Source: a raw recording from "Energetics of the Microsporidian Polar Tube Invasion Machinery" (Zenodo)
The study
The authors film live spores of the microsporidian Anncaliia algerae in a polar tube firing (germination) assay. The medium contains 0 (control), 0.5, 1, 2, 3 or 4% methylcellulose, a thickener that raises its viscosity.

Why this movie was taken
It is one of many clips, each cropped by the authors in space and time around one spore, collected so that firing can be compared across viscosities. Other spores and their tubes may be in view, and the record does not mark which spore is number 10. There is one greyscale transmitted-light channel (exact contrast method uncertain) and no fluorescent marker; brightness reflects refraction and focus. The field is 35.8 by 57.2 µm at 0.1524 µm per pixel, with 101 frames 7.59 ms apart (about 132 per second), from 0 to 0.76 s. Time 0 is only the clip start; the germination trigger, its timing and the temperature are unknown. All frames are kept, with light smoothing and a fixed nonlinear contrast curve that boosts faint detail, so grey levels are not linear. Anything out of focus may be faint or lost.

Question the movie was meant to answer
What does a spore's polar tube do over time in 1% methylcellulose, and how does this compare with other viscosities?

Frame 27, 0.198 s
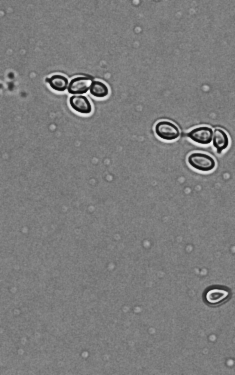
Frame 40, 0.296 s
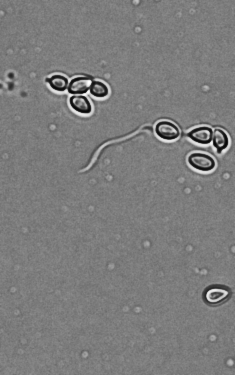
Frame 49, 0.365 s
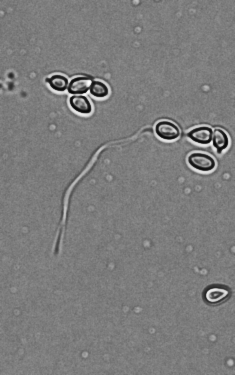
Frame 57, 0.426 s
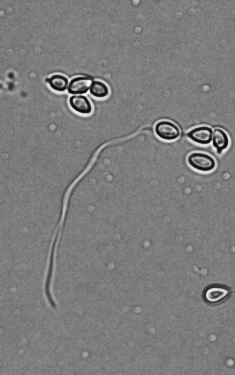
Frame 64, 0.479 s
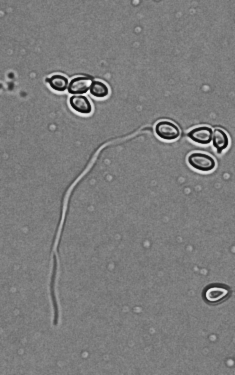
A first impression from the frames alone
A polar tube crosses a neighbouring spore; sliding past, piercing and a second discharge are not yet separated. The tube reaches the neighbour by about 0.11 s. The neighbour jumps about 0.3 µm and turns slightly at 0.159-0.175 s, and a dark line appears across its lower interior from about 0.167 s. Tube then emerges near its far pole at 0.198-0.205 s. The neighbour keeps its new position while about 39 µm more tube grows beyond it, and its wall outline stays intact. Sliding over or under is the simplest reading. Exit close to the far pole, the altered interior and the change of course after exit also keep two alternatives open: passage through the spore, or the neighbour's own firing triggered by contact. The lasting displacement with no later drag suggests that the wall already everted stays stationary while new tube passes inside it.

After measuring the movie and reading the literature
A firing polar tube nudges past another spore
In one movie, a microsporidian spore's shooting tube meets a neighbouring spore, the neighbour shifts by about a third of a micrometre, and the tube crosses its outline in about 40-50 milliseconds and keeps growing; the neighbour did not fire, but one focal plane cannot show whether the tube went over, under or through it.

The deciding test for the main question, the depth of the tube at the neighbour, could not be run: there is one focal plane. What follows is one event.

A microsporidian spore infects by shooting out a long tube that turns inside out at its tip. Here the tube is aimed at a spore about a micrometre away. Does it slide past, pierce it, or make it fire?

The event is real. The tube bridges the gap by 0.10-0.11 s. The neighbour is still until frame 21, then shifts about 0.32 µm in some four frames, mostly sideways, with a brief forward push and twist. Two stationary control spores stay within about 10 nm.

With the neighbour's own motion removed, a dark line lies across its interior in 79 of 79 frames from frame 23; a same-size box in an unfired spore does not change. The line's front enters on the tube side in frames 21-25, and tube appears beyond the far edge at frames 27-28. The last 0.5-1 µm is too faint to trace. Averaging cannot have made this, as it is in single frames; alignment or a slight roll could have added some interior change, and projection is exactly why over, under and through look alike.

A second discharge is unlikely. While 37 µm of tube grows beyond the neighbour, the first spore's interior keeps changing and brightening; the neighbour's mean stays flat. It still changes somewhat more than the unfired control.

Piercing is not excluded. The outline is intact, but its area falls 2%, and the interior away from the line brightens by about 8 grey levels and stays so. That step is complete by frames 23-26, fitting an optical fringe or small roll better than leakage. Sliding over or under is preferred at about 85%. Spores in this assay are dried onto a coverslip, so a single lasting shift is plausible.

Of five other movies, one shows a crossing. In 0.5% methylcellulose a tube crosses two spores of a triplet as a steadily defocusing ribbon continuous with the tube outside, as expected for passage outside the spores. Those spores move 35 nm or less in sampled frames, and a spore skirted in another movie does not move. The shift is thus seen in this one event only.

That the neighbour is not carried along later agrees with eversion, but a spore stuck to glass would resist a sliding tube too. Eversion with only the tip moving is already the framework of the nearest paper, PMC10942582. No tube-spore collision was found in the passages read of six papers; figures and videos were not visible. This is an illustration of a tube passing an obstacle, not a mechanism.

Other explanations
1. Piercing, about 10%. For: the line crosses the interior in projection; the rest of the interior brightens by about 8 grey levels and stays so, whole-interior mean 124.7 to 131, and outline area falls 2%. Against: outline intact; the brightening is complete by frames 23-26 and then flat (7.7, 8.2, 7.9, 7.2), with no progressive content loss; a bright fringe beside the tube or a slight roll would do the same. Not excluded.
2. Contact-triggered second discharge, about 3%. Against: the front runs from entry side to exit; after exit the first spore's interior keeps changing (rms against f28-34 29 to 40, mean 127 to 148) while the neighbour's changes 3 to 8 with mean flat at 130.6-131.2. The firing spore is the positive control. For: the neighbour's 3-8 exceeds the lower spore's 1.6-2.0, and the tube is not traced over the last stretch to the far wall.
3. The line is only the neighbour rolling, about 2% as whole account. A small roll probably contributes to the interior change; it would not make a moving front joined to the outside tube.
4. Drift, focus or display artefact, below 1%: stationary controls unchanged, no exact repeated frames.
Separate claim, stationary everted wall: agrees with the published model, but untested here. A neighbour stuck to glass would also resist a sliding tube, and the distal tube moved sideways by up to about 1 µm before settling.

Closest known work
Nearest: PMC10942582 (opened, passages): same species, assay and data; eversion with only the tip moving. Left as new: a description of one tube meeting, shifting and passing another spore, not found in the passages read.
PMC7526891 (opened, passages): A. algerae firing and nuclear transport, consistent with eversion; no match for neighbor, obstacle, pierc, adjacent spore.
PMC10931468 (opened, passages): V. necatrix firing, mean maximum about 281 µm/s; no collision passage found.
PMC7040029 (opened, passages): whether the tube pierces a host cell membrane; host cells, not spores.
PMC10381864 (opened, passages): fired tube pierces or attaches to host cells.
PMC10468886 (opened, passages): review; nothing relevant found.

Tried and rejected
The initial-length script returned no tube in three movies where one is visible and an implausible early plateau in the 0% movie, so it cannot show that the slow advance at contact is unusual. By eye the unobstructed 1% spore 3 tube advances smoothly in frames 11-20, but firing starts slowly anyway; no contact-induced pause is claimed.
The tip trace has spurious drops near frames 49-51; peak speeds there were discarded. Kymograph bands at constant arc length were not used as proof of a stationary wall, because they also reflect depth. The line fit of a check mixed in wrong minima outside the interior; only its x 160-182 signal and the direct exit profiles are used.
The first version of this report cited the 0.5% crossing as support before looking inside those spores, and did not report the neighbour's own interior brightening; both were checked in a check. Literature: four searches, openly licensed papers only.

